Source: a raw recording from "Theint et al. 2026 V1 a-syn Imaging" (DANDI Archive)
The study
Lewy body dementias involve alpha-synuclein aggregates in cortical neurons and impaired visual perception. The authors injected primary visual cortex (V1) of Thy1-jRGECO1a mice with alpha-synuclein pre-formed fibrils, which seed aggregates, or a control solution, and imaged the awake mice through a cranial window over the following months.

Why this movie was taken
It is one of many recordings made to compare spontaneous and visually evoked activity. Mouse 122, awake and head-fixed, is filmed by two-photon microscopy 8 months after injection, 70 µm deep in V1; the file does not say which injection it got. jRGECO1a is a red calcium indicator that brightens in neurons and their processes when they fire; it does not report aggregates. Left: fluorescence, fixed contrast. Right: same field, rise above each pixel's 30th percentile (dF/F, 0 to +60%, smoothed); faint flickering grain is photon noise. By protocol, gratings drifting in one of 8 directions appeared for 1 s with 3 s of gray between; onsets and directions are not in the file. The clip is a 59.6 s excerpt of 150 frames, each averaging 4 raw frames taken at 10 Hz (0.4 s per frame), so fast events are blurred. Pixels 1.1 µm. Sideways motion was aligned; motion in depth and bleaching were not corrected.

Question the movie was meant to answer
What calcium activity, if any, occurs in this V1 field during grating viewing, and where and when?

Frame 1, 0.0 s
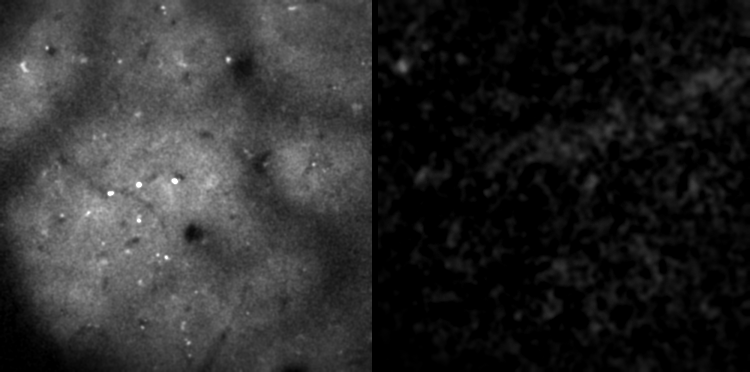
The tissue here is the superficial neuropil of V1, in or near layer 1, where apical dendrites of deeper pyramidal neurons mesh with incoming axons. These neurons express jRGECO1a, which brightens when spikes or synaptic input let calcium in. Few cell bodies lie at this depth, so the even glow is mostly the pooled signal of unresolved dendrites and axons. Broad dim bands are probably shadows of pial vessels absorbing light, and the round dark holes probably vessels diving into cortex. The compact bright puncta could be indicator accumulated in lysosomes, lipofuscin or bright processes; they cannot be read as alpha-synuclein aggregates.

In healthy V1, drifting gratings drive direction-tuned neurons, while locomotion and arousal modulate much of the network. The experiment asks whether this network, seeded or control, still activates during viewing.

At the moment the field is near baseline. The neuropil shows only a faint, diffuse rise in an oblique band toward the upper right, partly over a vessel shadow, so weak dendritic and axonal calcium, a blood-volume change or slight depth motion could each explain it. One small curved bright structure at the upper left is also modestly raised, perhaps a single active process. No strong population response is under way.

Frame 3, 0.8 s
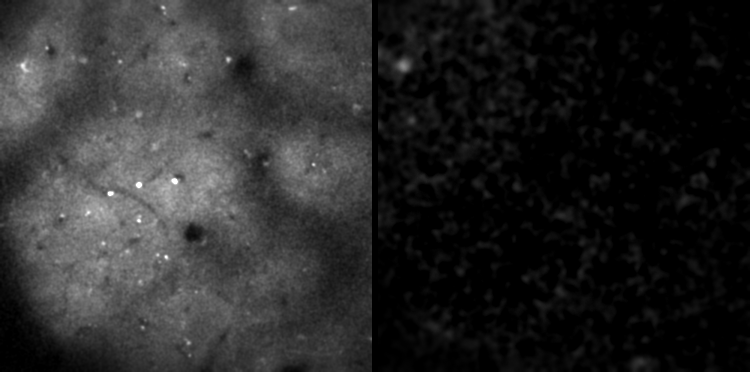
The neuropil stays near baseline, with no population response in the dendrites and axons of this field. The faint oblique rise moved toward the left side of the central tissue patch at 0.4 s, along its border with a vessel shadow, and was gone by 0.8 s.

Its weakness and its position along that border fit a small tissue displacement or a change in vessel shadowing better than a calcium wave, although brief, weak synaptic input is not excluded. A thin, curved dark line through the central patch, probably a capillary, stays visible throughout, so any shift in imaging depth was small.

The small curved structure at the upper left dims and then recovers. This could be low-level activity in one process, but its fluctuation is too small to call a transient. Without stimulus times, this quiet could be a gray period or an unanswered grating.

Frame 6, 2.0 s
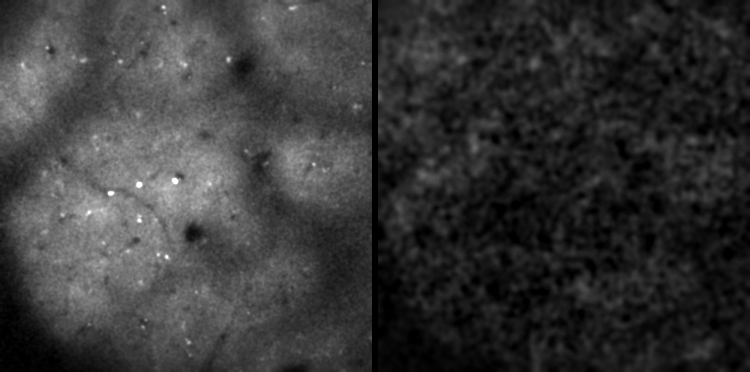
The neuropil brightens across nearly the whole field: it is up about 4% at 1.2 s, peaks near 12% at 1.6 s and has lost about half of that by 2.0 s. Bright tissue, dim tissue and the vessel shadows all gain by a broadly similar fraction, as a signal carried by the indicator in dendrites and axons should. A brief pooled calcium rise is therefore the likeliest reading, as arousal, movement or a grating could produce; in other recordings V1 neuropil answers moving gratings reliably and coherently across the field [PMC5519560]. Without stimulus times I would not yet call it visual.

Some structures do change focus. The curved bright structure at the upper left fades abruptly at 1.6 s while a neighbouring punctum brightens, and another punctum appears beside the bright ones in the central patch. The probable capillary keeps its contrast, however, so depth motion is a contributor rather than an obvious cause of the general rise.

The curved structure's earlier flicker now looks more like motion in and out of focus than activity in one process.

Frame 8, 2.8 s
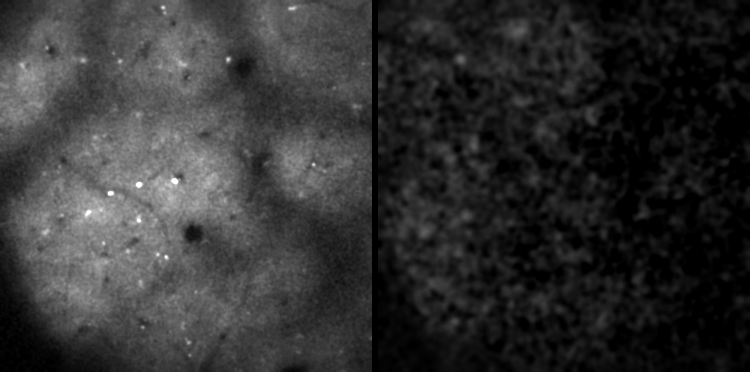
The neuropil's general brightening is ending unevenly: the right-hand third of the field is nearly back to baseline by 2.8 s, while the left side keeps a modest rise of about 7%. Pooled dendritic and axonal calcium could decay like this if input lasts longer on one side, although the boundary ignores the tissue patches, and a slight tilt of the tissue could add to it. The probable capillary keeps its contrast, so there is no sign of a large depth change behind the fall.

One small site in the upper left of the central patch is a better candidate for local activity. It is faintly raised at 2.0 s, peaks at 2.4 s, when an elongated ring about 15 µm long stands out in the fluorescence, and largely fades by 2.8 s. A bright rim around a darker centre suits a small cell body with the indicator kept out of its nucleus, or a looping process, with a brief calcium rise; a structure passing through focus is still possible.

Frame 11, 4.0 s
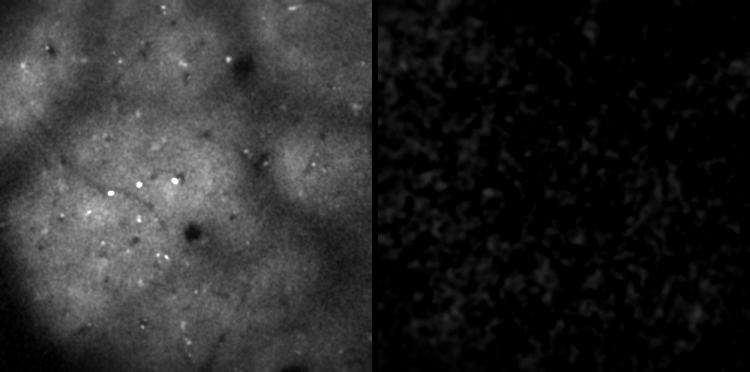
The neuropil finishes returning to baseline: the faint rise left over the left side shrinks through 3.2 s and is nearly gone by 4.0 s, with no new population activity in the dendrites and axons. The fall has two parts. About half of the peak was lost within 0.4 s, and a weak tail of some 3 to 5% then lasted about a second and a half. The quick part is in line with jRGECO1a, whose signal halves within a few tenths of a second in mouse V1 neurons [PMC4846379, PMC6181368]; the tail probably reflects asynchronous, waning input, with slow focal drift as the alternative.

The earlier candidate site in the central patch is close to silent again. One small spot toward the lower right brightens weakly at 3.6 s and fades by 4.0 s, too small and brief to call a transient.

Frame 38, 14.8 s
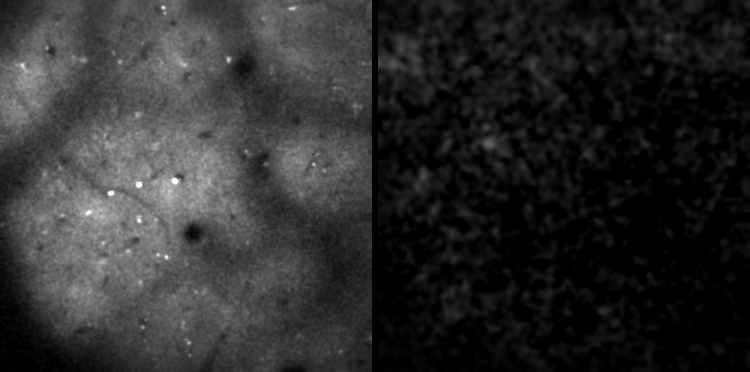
The neuropil swings repeatedly through this interval. Dendrites and axons across the field rise together to about 10% near 6.0, 10.0 and 14.0 s, with a smaller rise at 8.0 s and drops below baseline at 4.4, 7.2 and 8.8 to 9.2 s. With the first rise at 1.6 s, the larger ones come about every 4 s, the period of the grating cycle, so visual drive is now a serious candidate; the 8.0 s rise is off that beat and is probably spontaneous or arousal-linked. Stimulus times would be needed to decide.

Local events fall outside the beat as well as on it. A small V-shaped process in the upper left of the central patch flares at 8.8 and 9.2 s, exactly while the neuropil is in a trough, so it cannot be part of the general rise and is a good candidate for a calcium event in one dendrite or small cell. Close by, a short bright stretch with thin offshoots stands out at 14.4 s and leaves a weak spot by 14.8 s, a shape that fits part of an apical dendritic tuft. It lies near the site that flickered at 2.4 s.

The curved upper-left structure peaks at 12.4 s while the neighbouring punctum is clearer at 10.8 and 14.0 s; this alternation favours some depth motion, so passage through focus is not excluded for the local sites.

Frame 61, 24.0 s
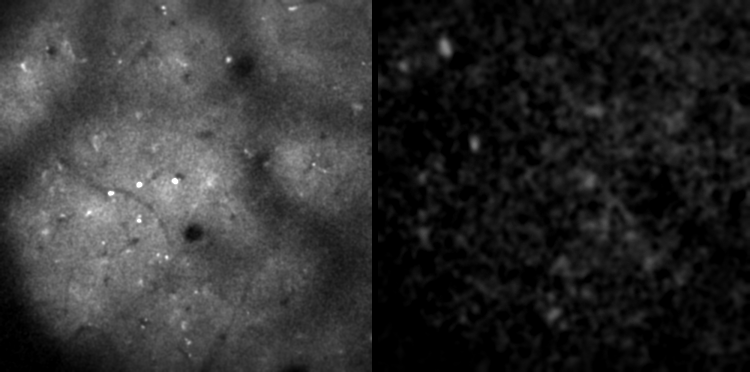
The neuropil keeps its roughly 4 s beat: dendrites and axons rise by about 11% at 18.0 to 18.4 s and 13% at 22.0 s, with a further off-beat rise of 9% at 23.6 s and smaller ones near 16.4 and 17.2 s. Pooled calcium remains the likeliest cause, and the spacing of the larger rises suits one response per grating.

A short process in the upper left of the central patch brightens above its surroundings from 18.0 to 19.2 s and again from 22.0 to 24.0 s. It lies beside the site that branched at 14.4 s, so the same dendrite or small cell probably activates repeatedly, largely in step with the neuropil.

A small elongated, at times V-shaped, structure low in the central patch does the opposite. It is raised from 16.4 to 17.6 s, is at its clearest at 20.4 and 20.8 s while the neuropil is quiet, and is weakly raised at 24.0 s. The puncta beside it hold steady, which favours a calcium rise in a dendritic fork or axon. The curved upper-left structure, earlier suspected of moving through focus, is high at nearly the same times and fades as the neuropil rises, however, so a depth shift repeated in every cycle could also reveal both. A faint fork beside the diving vessel is equally ambiguous.

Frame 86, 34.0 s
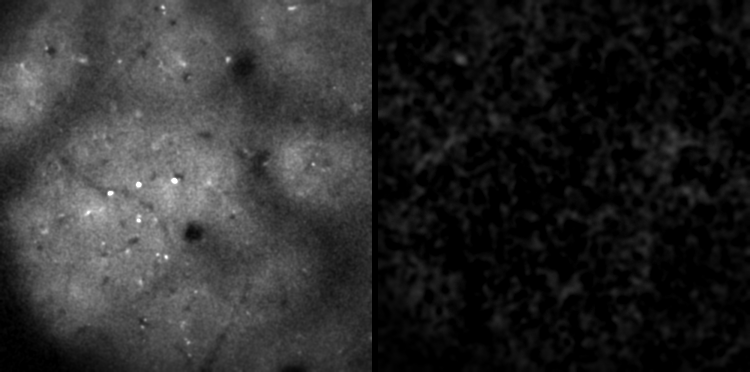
The neuropil rises twice more on its 4 s beat, by about 10% at 25.6 to 26.0 s after a deep trough at 24.8 s, and then by 14% at 30.0 s, the largest rise so far. The second is still present at 30.4 s and gone by 30.8 s. Fast collapse and an even fractional gain across bright and dim tissue fit pooled dendritic and axonal calcium. A bright curve beside the right-hand patch follows a vessel edge at 29.6 to 30.0 s, so some displacement contributes there.

The short process in the upper left of the central patch brightens with both rises, at 26.0 to 27.6 s and 30.0 to 30.4 s, as a repeatedly recruited dendrite or small cell would. The low fork and the curved upper-left structure brighten together again at 28.0 to 28.8 s, between the rises, which keeps a cyclic depth shift as an alternative for that pair.

Two sites behave independently of the field. A spot below the upper diving vessel stays raised from 30.4 to 31.6 s while the neuropil falls. A ring about 13 µm across, in the tissue above the central patch, flares at 32.4 s and is faint by 32.8 s. Its bright rim and dark centre identify it as probably a small neuron's cell body, and the quiet background favours a brief calcium event.

From 30.8 to 34.0 s the network stays near baseline, so the rise that the beat predicts at 34.0 s does not come.

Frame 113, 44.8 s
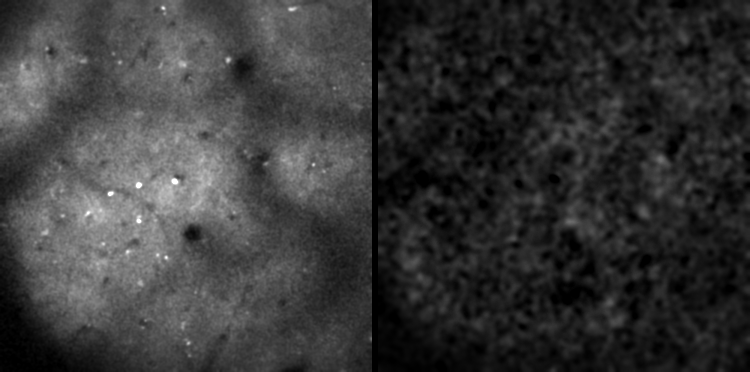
The neuropil loses its regular beat for several seconds, showing only modest rises of 7 to 8% at 35.2, 36.4 and 37.6 s, and dips to about 8% below baseline at 40.4 s. A large pooled calcium rise then follows: dendrites and axons across the field jump by about 11% in 0.4 s to 41.2 s, peak at 13% at 41.6 s, weaken by 42.4 s and are near baseline at 42.8 s. The probable capillary keeps its contrast, so depth motion explains little of it. Arousal, movement or a grating could each drive it.

A small cell body above the right-hand patch gives this interval's clearest local event. A faint ring appears at 36.0 s, flares at 36.4 to 36.8 s and fades after 37.2 s, and brightens more weakly at 41.2 to 41.6 s. The ring shape fits a neuron whose nucleus excludes the indicator, and the punctum beside it does not brighten with it, so its own calcium rise is likelier than a focal shift.

A compact site in the upper left of the central patch, where the V-shaped process flared at 8.8 s, flares above the general rise at 41.2 s and fades over 41.6 s. A bright punctum in the same patch flares at 35.2 s, perhaps from focus. A short process on the patch's right side stands out only at 42.4 s.

The field falls below baseline by 44.0 s, right side first, without visible vessel dilation. A steep new rise is under way at 44.8 s.

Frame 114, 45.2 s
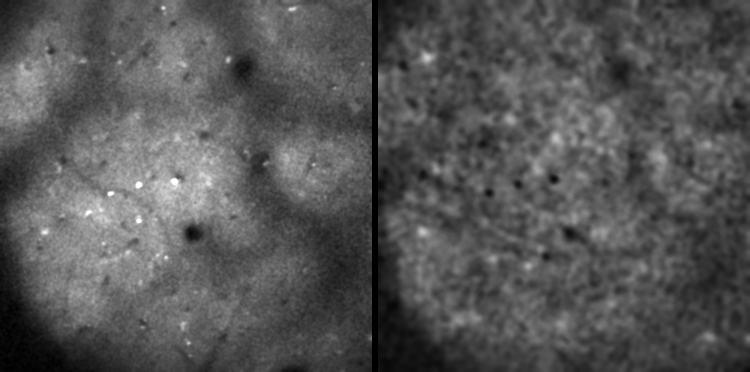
The neuropil now reaches its largest rise so far, about 22% above baseline. The climb was already under way at 44.8 s: calcium signal rose by some 15 percentage points from 44.4 to 44.8 s, starting below baseline, and by another 14 by 45.2 s. Pooled calcium entry into many dendrites and axons is the likeliest main cause. Several of the brightest puncta stay dark in dF/F while the tissue around them rises, including some well below the top of the display range; a general gain in brightness or lighter blood absorption should have lifted them in proportion. Light collected over the diving vessels rises by a similar fraction to the tissue, so their dark look in dF/F is no test. The probable capillary keeps its contrast, which argues against a large depth shift. The breadth suits arousal, movement or a grating that recruits many inputs, but the movie cannot separate these.

Some focus change is still present: a punctum at the left of the central patch brightens much more than its surroundings. For that reason the small hot spots, including one beside a small vessel at the upper left and a faint thin streak below the capillary, cannot be assigned to active processes.

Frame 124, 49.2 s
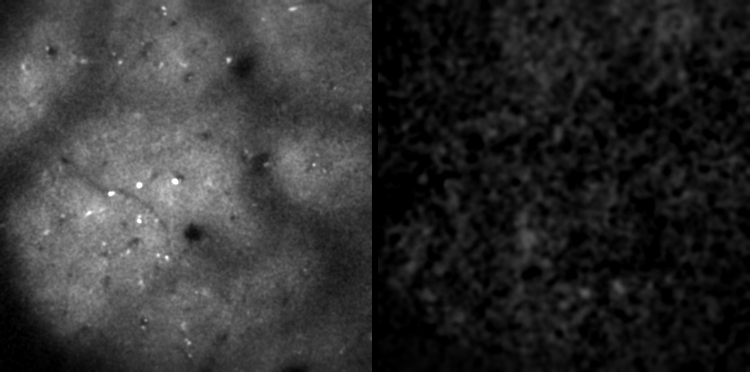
The neuropil's large calcium rise ends quickly: dendrites and axons fall from about 22% at 45.2 s to 16% at 45.6 s and 4% at 46.0 s, with only a weak remnant, mainly on the left, at 46.4 s. Losing most of the signal within a second fits jRGECO1a clearing after a brief, synchronous burst of input. The probable capillary stays traceable throughout the fall, so depth motion is unlikely to account for most of it.

Nearly the whole field then drops about 6% below its usual baseline at 46.8 to 47.2 s and is back at baseline by 48.0 s. A similar dip followed the 41.2 to 41.6 s rise, but comparable dips also came just before the rises at 10, 26, 41.2 and 45.2 s. They therefore look more like lulls in ongoing activity than an after-effect of each burst. Delayed blood inflow absorbing more light could contribute, although no vessel visibly widens.

By 49.2 s the neuropil is faintly raised again. Small spots near and below the lower diving vessel could be active processes, but focus may contribute.

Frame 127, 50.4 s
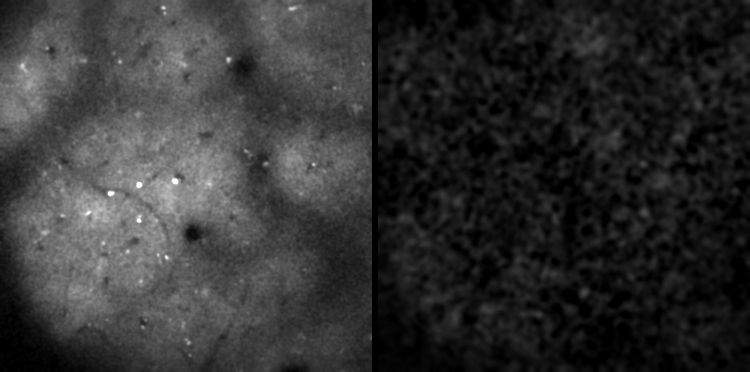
The neuropil shows no new population response: its faint general rise drops back to baseline by 49.6 s, leaving only weak traces, mainly on the right, then returns gradually at 50.0 and 50.4 s to about 5%. Such a shallow swing could be a momentary lull in ongoing input to dendrites and axons, but is also within reach of focus or blood-absorption changes.

The 4 s beat of larger rises predicted one near 49 to 50 s, and this weak swing is all that appears. If the earlier rises answer gratings, this one drew little response, as direction preference or a change in arousal could explain; if they are spontaneous, the rhythm has simply faltered.

The probable capillary keeps its contrast, so no large change in depth is evident. The spots near the lower diving vessel vanish at 49.6 s with the field; one is faintly back at 50.4 s, too weak to establish independent activity.

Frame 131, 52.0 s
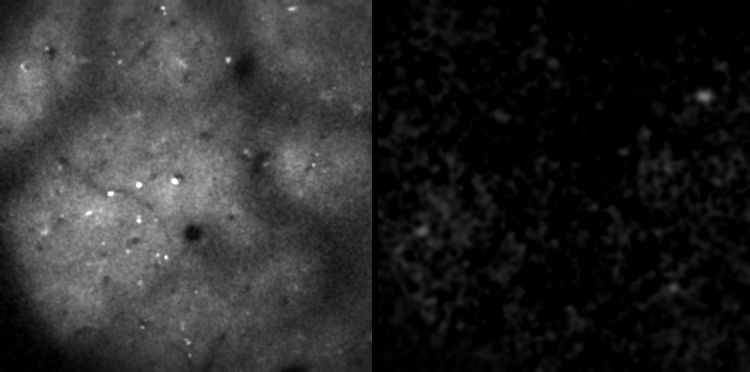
A small neuron above the right-hand patch becomes active while the surrounding neuropil quiets. Its cell body, the ring that flared at 36.4 s, is silent at 50.8 s, brightens by roughly 45% at 51.2 s and stays raised through 52.0 s as the dendrites and axons around it fall to baseline. In fluorescence it is again a ring roughly 12 µm across with a dark centre, as expected if the indicator is kept out of the nucleus. The punctum beside it does not brighten at onset and the probable capillary keeps its contrast, so calcium entry with firing sustained or repeated over nearly a second is likelier than a change in focus. A few puncta elsewhere do shift in brightness around this time, so a small focal contribution is not excluded.

A weaker site at the left of the central patch is raised from 50.8 s and stays so through 52.0 s. It coincides with a bright punctum, so slight motion explains it as well as calcium does.

The neuropil's fall is steepest by 51.6 s across the top and centre, leaving faint remnants to the left and, by 52.0 s, on the right.

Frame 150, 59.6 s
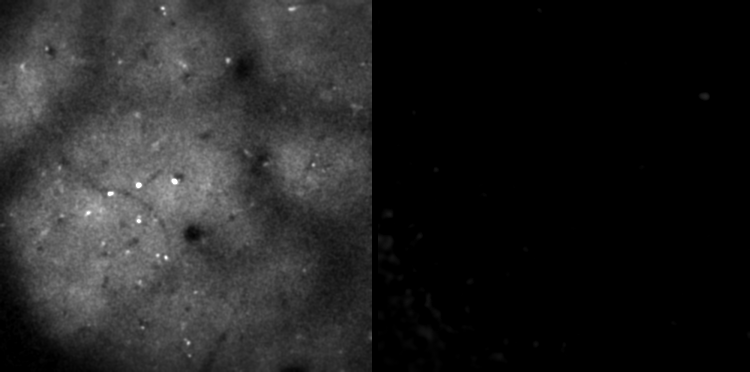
The neuropil rises on the 4 s beat at 53.6 s, by about 9%, and at 57.6 s, by 13%, with an off-beat rise of 8% at 55.6 to 56.0 s between them; it then falls about 9% below baseline almost everywhere by 59.6 s, right side first, as deep as the troughs near 9 and 25 s. The probable capillary keeps its contrast, so pooled calcium plausibly drives the rises, with a lull or blood absorption behind the dip. Rises about 2 s apart cannot all be onset responses on a 4 s grating cycle; spontaneous or arousal-linked activity probably contributes.

The neuron above the right-hand patch stays bright to 53.6 s, fades by 54.4 to 54.8 s, then flares again at 55.6 s and remains raised, fluctuating, to 59.6 s, when its ring is still visible against the dimmed neuropil. That outlasts a single transient and suggests repeated firing, although a structure staying in focus could contribute.

A compact bright site in the upper central patch flares at 58.4 s and is nearly back by 59.2 s, a candidate for a brief dendritic or somatic event. A weaker spot beside the lower diving vessel is raised from about 55.6 s and clearest from 57.6 to 58.4 s.

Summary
The pooled dendrites and axons of superficial V1 rose and fell together, usually by about 10 to 14% and lasting roughly a second, while a few compact sites brightened on their own schedule. The largest rise, 22% at 45.2 s, collapsed within a second; the next largest came at 30.0, 41.6, 57.6 and 22.0 s. Calcium is the likeliest main cause: rises were similar in fraction over bright and dim tissue, the brightest puncta, probably inert indicator in lysosomes [PMC4846379], gained no more than the tissue around them, and the probable capillary kept its contrast. A general gain, lighter blood absorption or a large depth shift would not give that pattern. Troughs 6 to 9% below baseline recurred, at 7.2, 9.2, 24.8, 40.4, 44.4, 47.2 and 59.6 s among others.

The best local event is a ring-shaped neuron above the right-hand patch. It flared at 36.4 s, weakly at 41.2 s, and was active from 51.2 s to the end, with a short gap near 54.5 s. Other candidates were a V-shaped process at 8.8 and 41.2 s, a ring-shaped cell at 32.4 s, and a short process that brightened repeatedly with the neuropil. A fork seen near 17, 20.4 and 28 s is less certain, because a structure suspected of moving through focus brightened with it.

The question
Partly. Activity occurs as brief rises across most of the neuropil, plus local events, best in the right-hand neuron from 51.2 s. The larger rises, near 1.6, 6.0, 10, 14, 18.4, 22, 26, 30, 41.6, 45.2, 53.6 and 57.6 s, fall about 4 s apart, the grating cycle; 12 of 15 cycles show a clear one, and averaging by cycle gives a swing from 0 to about 9%. Chance fluctuations of similar smoothness rarely match this. The same period appears in this mouse viewing gratings at 5 months and in another mouse viewing gratings at 8 months, but not clearly in a mouse facing a black screen. Many rises were therefore probably visually evoked. The rise is missing near 34 s and weak near 38 and 50 s, and off-beat rises come at 8.0, 23.6 and 55.6 s. Other grating recordings, from one further mouse and from this one at 50 µm, lack a clear beat. Without stimulus times, visual locking is unproven; direction tuning and injection effects cannot be judged.

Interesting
1. The neuropil's 4 s rhythm could be stimulus-locked input, with skipped cycles reflecting direction preference or arousal. I am fairly confident in the rhythm and moderately in its visual cause. Stray screen light explains little, because the darkest tissue gained least; grating-evoked movement could still contribute. Aligning to logged onsets, randomising intervals and tracking running and pupil would separate these.

2. The right-hand neuron changes from silence to activity lasting seconds, longer than one grating. It could be entering a more excitable state, as in arousal or hyperexcitability. Its ring shape and the unbrightened punctum beside it make me confident it is an active cell body, but slow focal drift may add to the change. Volumetric imaging with a calcium-insensitive structural label would test this.

3. The field repeatedly dips below baseline, before rises as often as after them. Baseline here is a low percentile of the same clip, so some dips are expected. They could be lulls in ongoing input; blood absorbing more light seems a smaller part, since no vessel area followed the signal and reported blood artefacts in two-photon population signals in V1 are nearer 1% [PMC12119086]. Simultaneous vessel imaging and a structural reference would help.

